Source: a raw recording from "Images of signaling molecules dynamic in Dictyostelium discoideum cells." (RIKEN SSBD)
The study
The collection compares where and when two chemotaxis signals, soluble guanylyl cyclase (sGC, which makes cGMP) and the lipid PIP3, are found in starved Dictyostelium amoebae. Cells migrate spontaneously or receive the chemoattractant cAMP as a micropipette gradient, a uniform step or brief pulses.

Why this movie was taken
It is one of several pulse recordings with different flash lengths (0.5, 1.5 and 2 s among those listed). Cells starved 5-7 h lack both guanylyl cyclase genes (gc-null, AX3 background) and express GFP-tagged full-length sGC (grey), which shows where the protein is, not how much cGMP is made. They lie on glass in a flow chamber with 4 mM caffeine, which blocks their own cAMP production, and 5 nM caged cAMP. One 405 nm flash upstream, logged at 30.0-30.5 s (frame 11, counting from 1), releases cAMP that flows past within a few seconds. The cAMP is not visible; flow direction is unknown. Single confocal plane, 31 frames about 3 s apart, 0 to about 90 s; 0.127 µm per pixel (enlarged 2x), field about 68 by 96 µm. Lightly smoothed, fixed contrast, no bleach or drift correction.

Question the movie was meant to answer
Does the distribution of sGC-GFP within the cells change after a brief cAMP pulse, and if so where, when and for how long?

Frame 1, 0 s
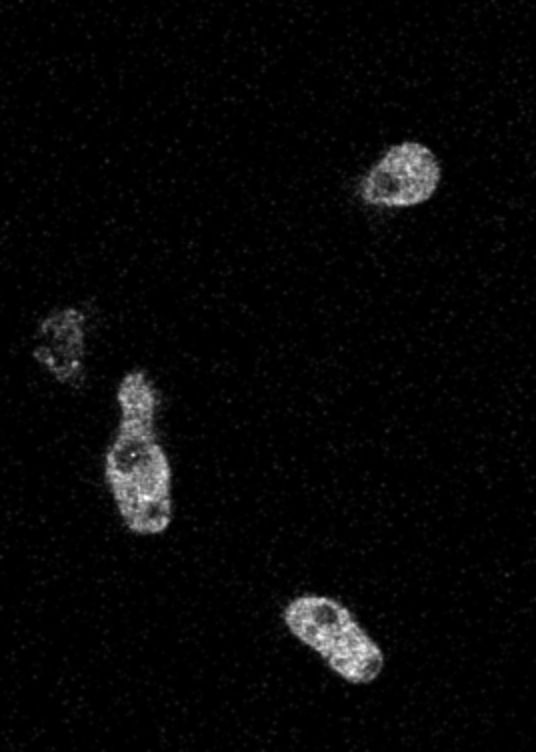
These starved Dictyostelium amoebae are ready to read cAMP but have not yet been given a pulse. From other work, cAMP binds the receptor cAR1 and acts through the G protein Gα2βγ to activate guanylyl cyclase within seconds; the resulting cGMP acts through GbpC to promote myosin II assembly, supporting the cell's rear and sides. The sGC protein also has a second role: it can bind the F-actin-rich cortex, and is known to gather at leading edges. Here sGC-GFP is the only guanylyl cyclase, and caffeine suppresses the cells' own cAMP relay, so the coming flash should test whether one short external pulse shifts sGC from cytosol to cortex, and how long it stays.

At rest, most sGC is cytosolic. It fills the three well-labelled cells in a grainy pattern and is reduced in rounded regions, probably nuclei or vacuoles. No cell has a continuous cortical rim; brighter stretches beside the dark regions may just be cytoplasm squeezed against the membrane. Two cells are elongated, and one carries a narrow extension, yet its tip is not clearly enriched, so shape alone does not reveal which end leads. The fourth cell is dim, either expressing little sGC-GFP or lying mostly outside the confocal plane.

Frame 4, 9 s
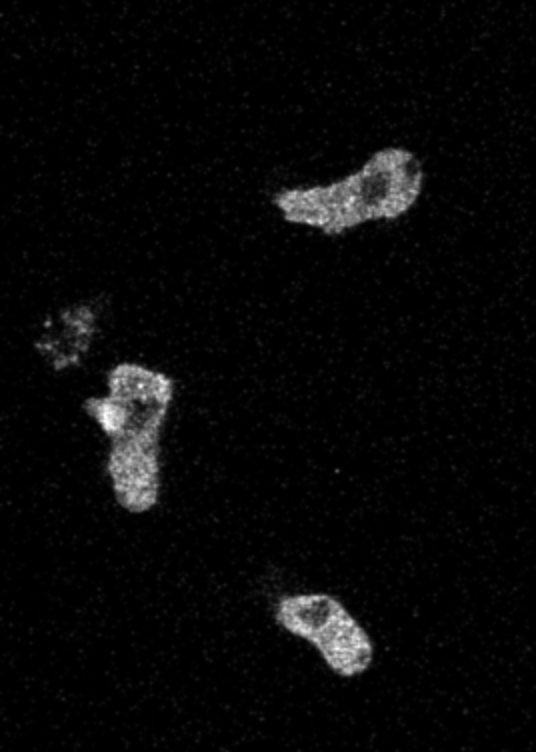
The cells are crawling spontaneously before any pulse, and one concentrates sGC locally at a new side protrusion without added cAMP. In the long cell, the narrow extension widens into a blunt front while the nucleus-like dark region moves toward it and the opposite end retracts, so the movement now reveals the leading end. sGC faintly outlines this front. A stronger patch then appears on the flank at 6 s, and by 9 s a small pseudopod projects there, brightest at its base. sGC is probably binding newly assembled F-actin, although without a volume marker some of the signal could come from how the cortex meets the confocal plane.

The rounder cell's pseudopod first appears as an island, then joins the body about 3 s later. It probably arched out of the plane and came down into it, so its real growth was slower than it looks. Its sGC stays close to cytosolic level, so protrusion alone does not guarantee strong enrichment. This is the baseline for judging the pulse.

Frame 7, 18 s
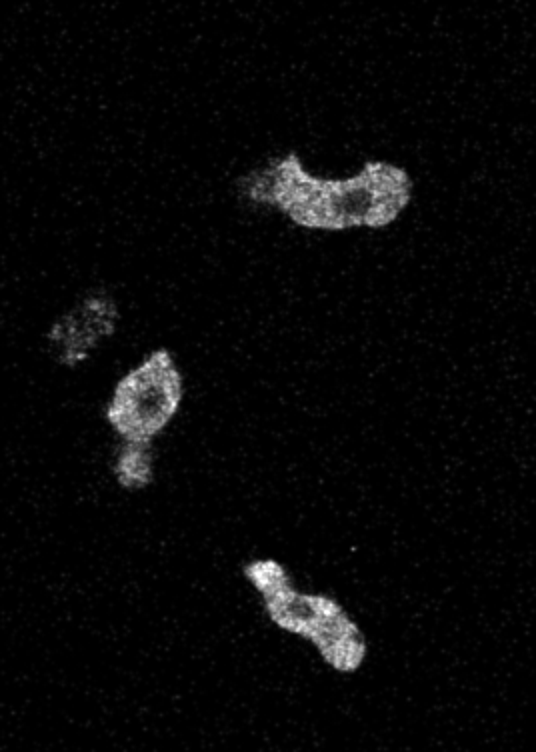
Still before the pulse, the cells keep making and abandoning pseudopods, and sGC follows some of these local events. In the long cell, the strong patch at the base of the flank pseudopod fades by 12 s. The projection narrows, keeping a brighter tip at 15 s, and is drawn back by 18 s to a small bright corner. Its F-actin was probably disassembling, releasing sGC, while the front sharpened and the rear retracted behind a narrow, dim neck, part of which may lie out of plane.

The lowest cell does the reverse: faint haze ahead of it becomes a bright tip at 15 s and a joined pseudopod at 18 s, brighter than the cell body. This suggests true enrichment, though the pseudopod entering the plane sets its apparent speed. The uppermost cell broadens its tapered end and bends with little lasting enrichment. These patches are local, last seconds and are unsynchronised, so a pulse response should stand out as simultaneous recruitment across cells.

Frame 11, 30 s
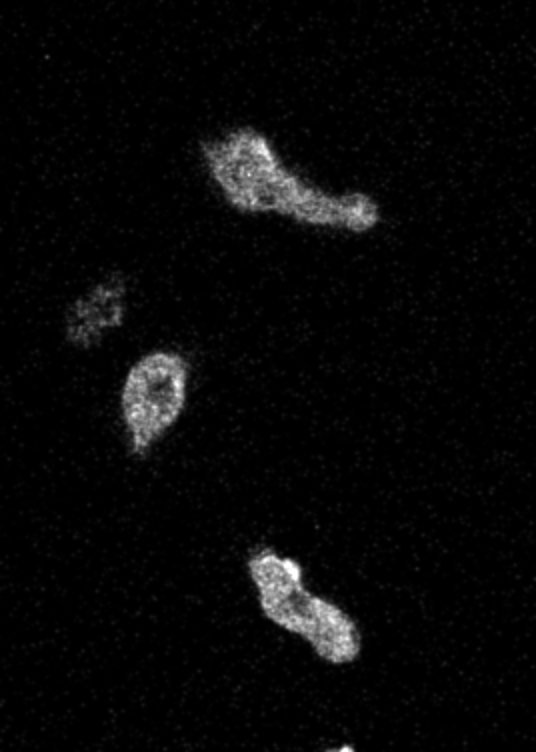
The cells reach the flash still in their spontaneous crawling state. The 30 s frame coincides with the flash, so there is no evidence yet of a response to cAMP.

The uppermost cell now shows clear polarity. The haze ahead of it becomes a broad front, its nucleus-like region moves forward, and its rear thins into a tail, probably squeezed by myosin II. sGC stays near cytosolic level in most of this front but forms a bright strip along one flank at 24-27 s, weaker and further forward by 30 s, probably on local F-actin. The long cell draws in its rear lobe, leaving a short taper by 27-30 s, while its pointed front rounds up.

The lowest cell keeps sGC at its pseudopod tip until about 27 s, then shows a brighter patch on that pseudopod's side at 30 s. Because only this cell does so, another spontaneous protrusion is likelier than a pulse response. A bright cell is also entering at the field's edge.

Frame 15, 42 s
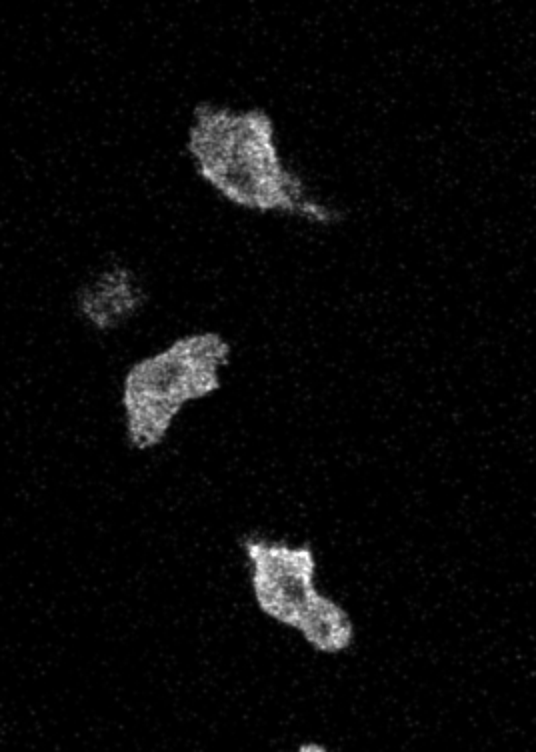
The pulse has probably reached the cells: about 6-12 s after the flash all three bright cells line more of their edge with sGC, although most sGC stays cytosolic and no cell forms a complete rim. From 33 to 39 s, the share of edge at least 25% brighter than the cytosol rises from 19 to 35% in the uppermost cell, 11 to 43% in the middle cell and 27 to 37% in the lowest. The first two had single frames near 35% before the flash, but never together. In companion recordings with 1.5-2 s flashes, most cells are strongly rimmed at 36-39 s, so the timing fits. In other work, cAMP brings sGC to the whole membrane and sGC excitation needs F-actin (PMC10933043).

The uppermost cell's front turns smooth and sharply bounded by 36 s, with a thin sGC line along one flank that breaks into spots by 39 s. The middle cell pushes out a bulge by 36 s that becomes a broad, ragged, mostly unenriched pseudopod by 39 s, when sGC briefly lines its sides and rear; the lining is gone by 42 s. The lowest cell's 30 s patch spreads along its widening front and persists to 42 s; it began before cAMP could act. The uppermost cell's tail thins by 42 s, through contraction or by leaving the plane, so it does not report cGMP.

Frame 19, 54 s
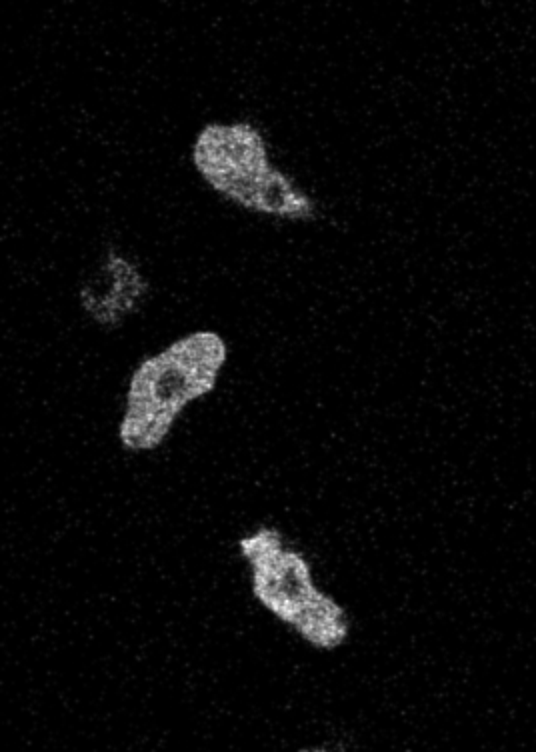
The cells now quieten together: by 45-48 s, 15-18 s after the flash, sGC has left most of the lined cortex in all three bright cells. At 48 s, sGC lines only 6% of the edge in the uppermost cell, 9% in the middle and 18% in the lowest, and stays low to 54 s. The middle cell's ragged pseudopod becomes a rounded lobe by 48-51 s. The uppermost cell's broad front narrows and pulls back, losing its flank strip and then its bright front corner, while its tail refills and thickens around a vacuole-like dark region.

The lowest cell differs partly: its front loses most of its sGC lining after 45 s, but one corner extends as a narrow pseudopod, still bright at 54 s.

In other work, the first F-actin response to cAMP comes about 12 s after a uniform stimulus and is lost from the periphery by about 15 s (PMC3795335), and cGMP acting through GbpC destabilises F-actin as a delayed brake on sGC (PMC10933043). That would probably explain both the lost sGC and the rounded fronts. Companion cells given longer flashes also quieten at about 45-57 s. Spontaneous pseudopod turnover looks similar in any one cell, and cGMP was not measured, but the shared timing favours the pulse.

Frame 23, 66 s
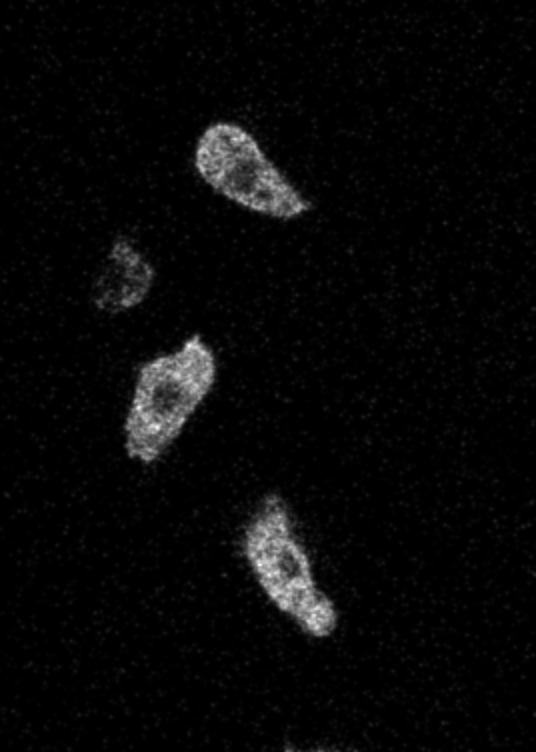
About 24-36 s after the flash, the cells leave the quiet period one by one, and sGC returns to the cortex while most stays cytosolic. The middle cell, rounded and quiet at 54 s, restarts first, at both ends. One end gains a small sGC-bright bud by 57 s that stays bright to 63 s, then dims to a narrow point by 66 s. At the other end, a thin sGC arc with faint haze beyond it at 57 s gives way to a pointed tip by 60 s, perhaps the old cortex left behind a new protrusion. At 60 s sGC thinly lines about half of this cell's edge. Competing ends suggest polarity is not yet settled.

The uppermost cell fills out its neck into a smooth teardrop and stays quiet to 63 s, then its rounded front becomes faintly lined with sGC at 66 s, before any protrusion. The lowest cell loses its bright front corner by 60 s, yet its front keeps extending, hazy and unenriched, as its rear narrows.

In other work, a second F-actin phase about 20-25 s after cAMP accompanies pseudopods (PMC3795335), and sGC can fire again after a 10-20 s refractory period (PMC10933043). The middle cell fits either, slightly late; with the cells out of step, spontaneous activity remains possible.

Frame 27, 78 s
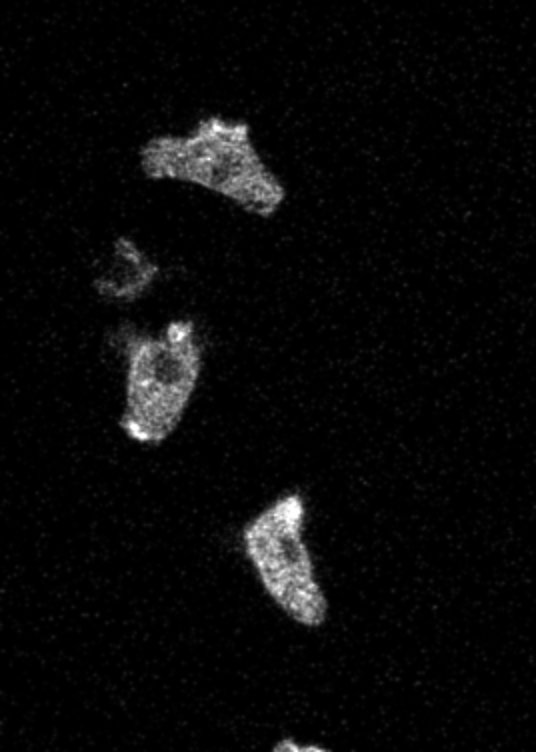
All three bright cells are now building new pseudopods 36-48 s after the flash, with the strongest sGC at particular cortical sites rather than all around the cell. The uppermost cell breaks symmetry twice as the faint sGC lining of its front recedes. A small sGC-edged bump at 69 s extends into a blunt arm that falls to near cytosolic level, while a bright corner at 75 s grows into a ragged, sGC-rimmed pseudopod by 78 s. Enrichment therefore seems to mark the start of protrusion, probably fresh F-actin, and fade as it extends.

The lowest cell's thin front gives way to a broad, sGC-rich one by 78 s, after haze suggests a protrusion entering the plane. The middle cell settles its polarity: its nucleus-like region moves toward the end bearing a bright knob, while the opposite end retracts yet keeps a strong sGC patch from 72 s. Such a patch may be leftover or contractile cortex, so sGC does not mark only fronts.

The cells restart at different times, and these protrusions come later than the second F-actin phase described at about 20-25 s (PMC3795335). Renewed spontaneous excitation after the quiet period is at least as likely as a timed second response to the pulse.

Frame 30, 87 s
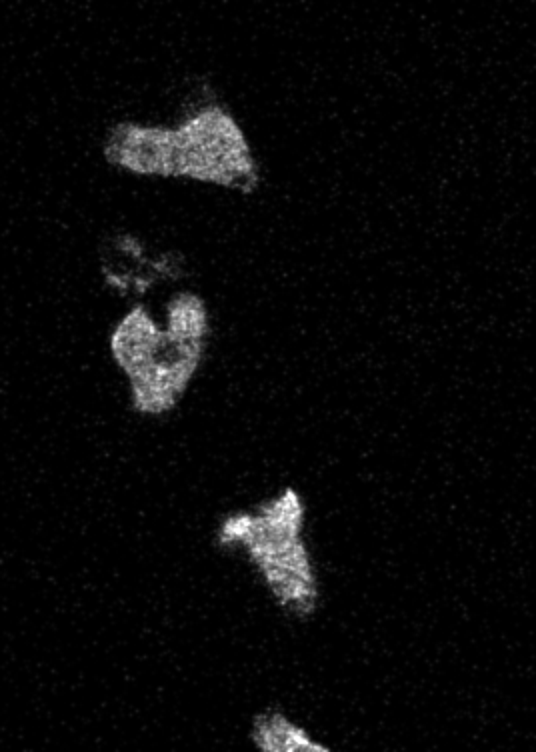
The cells resolve competing pseudopods 48-57 s after the flash, and sGC keeps moving between short-lived cortical sites and the cytosol. The middle cell has chosen its leading end but not one front: haze beside its bright knob becomes a broad, sGC-rich lobe by 81 s, probably entering the plane. By 84-87 s, both lobes lengthen around a cleft and fall to near cytosolic level. Its rear patch lasts to 84 s and is gone by 87 s as that end draws in, so this binding is also reversible.

The uppermost cell advances its unenriched arm about 4.5 µm as its rear retracts, while its sGC-rimmed pseudopod narrows to a bright tip, then leaves only haze by 87 s. It either withdrew or lifted out of plane. The arm shows that a pseudopod can keep advancing with little sGC, but the uncertain fate of the other means its sGC cannot be judged as a predictor of persistence.

The lowest cell's front splits: a point at its other corner becomes a bright knob by 87 s as the first corner dims. With no shared timing of sGC gain or loss, these events resemble pre-flash behaviour.

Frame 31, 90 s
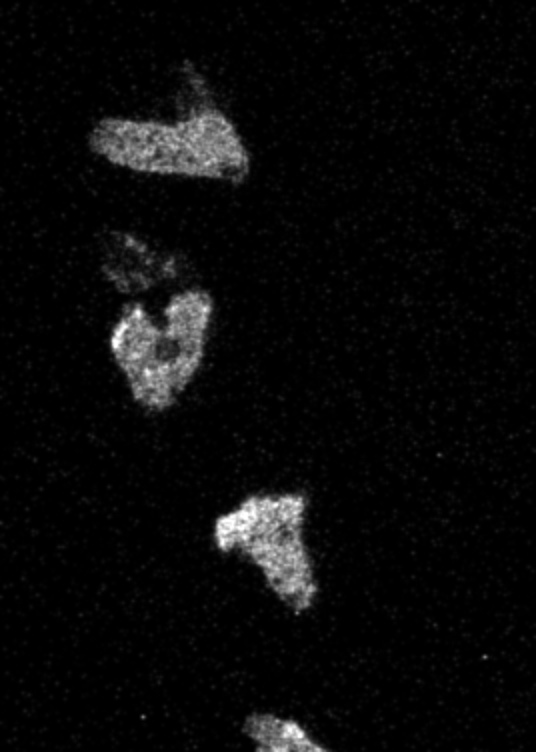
The cells end the recording about 60 s after the flash still moving, with sGC mostly cytosolic and gathering at local cortical sites. The lowest cell fills the gap between its two front corners, adding about 15 µm² in 3 s, and now has one broad front, with sGC richest toward the former knob while the other corner's bright point fades. Fast growth or a sheet coming down into the plane could join the corners this quickly.

The middle cell gains a sharp sGC arc on the outer flank of one lobe, without clear outward growth there, probably on fresh cortical F-actin. Its other lobe broadens slightly and its rear tapers. The uppermost cell's unenriched arm advances about 1.7 µm as its rear follows, while the haze beside it lengthens, so that second pseudopod probably lifted out of plane rather than withdrew.

Overall, no cell shows a complete sGC rim after the pulse. The likely response is modest and brief: more of the edge is lined in all three bright cells at 36-42 s, followed by a shared quiet period at 45-54 s. A response shorter than 3 s could be missed, and cGMP synthesis could rise without sGC relocating.

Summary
Starved Dictyostelium amoebae crawl by assembling actin at new pseudopods and retracting elsewhere. In other work, cAMP acts through cAR1 and G proteins to activate sGC, and sGC protein can also bind F-actin-rich cortex. Here sGC-GFP stayed mostly cytosolic from 0 to 90 s. Before the flash it already gathered at local sites, such as a side pseudopod at 6-15 s and another cell's front at 15-18 s, each for seconds. At 36-42 s, 6-12 s after the flash, all three bright cells lined more of their edge with sGC: about a fifth at 33 s, nearly two fifths at 39 s. Meanwhile the middle cell made a broad pseudopod and the lowest cell's sGC edge spread. By 48 s the lined share was about a tenth, and two cells had rounded while the lowest kept one bright corner. Activity then resumed out of step: the middle cell from 57 s, the uppermost from 66 s and the lowest by 78 s. At 84-90 s patches appeared and faded as the cells kept moving. Binding to newly formed F-actin probably explains the patches, but actin was not labelled.

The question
The movie answers this partly: probably yes, but weakly. Across three bright cells I saw no complete cortical rim. However, sGC lined more of the edge in all three at 36-42 s, on front edges and flanks and, for one frame, the middle cell's sides and rear. Most of this was gone by 45-48 s, so it lasted about 3-9 s and was followed by a shared quiet period to 54 s. The key frames are 33-54 s, with 0-30 s as the baseline. Companion recordings with 1.5-2 s flashes support the timing: most cells there are strongly rimmed at 36-39 s and quiet at about 45-57 s. In other work, sGC behaves as an excitable system that needs F-actin, with cGMP and GbpC as a delayed brake (PMC10933043); this fits the rise and fall. Caution is needed because there are only three cells, two reached similar lining in single frames before the flash, and the lowest cell's patch was already present at 30 s. There is no unflashed control, cAMP arrival was not verified, and a response shorter than 3 s could be missed. cGMP production was not measured.

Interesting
1. sGC often marks young protrusions, then fades as they extend. The uppermost cell's sGC-edged bump at 69 s became an unenriched arm that persisted. sGC may follow fresh actin rather than choose the lasting front. I am moderately sure of the pattern; cell thickness could contribute. Test: co-image LimE-RFP and a cytosolic volume marker in fast 3D, with and without latrunculin.

2. The middle cell held a strong sGC patch at its retracting end from 72 to 84 s. It could be leftover actin or a contractile cortex. The patch is clear, its cause is not. Test: co-image LimE and myosin II, and repeat in myosin II-null cells.

3. All four cells shifted toward the same side of the field, by about 4-15 µm, and the long cell did so before the flash. Cells in two companion recordings moved in mixed directions, so this is not a general rule of the setup. Flow-guided migration, leaked cAMP, stage drift or chance could explain it; my confidence is low. Test: track many cells with fixed beads, reverse or stop flow, and omit caged cAMP.

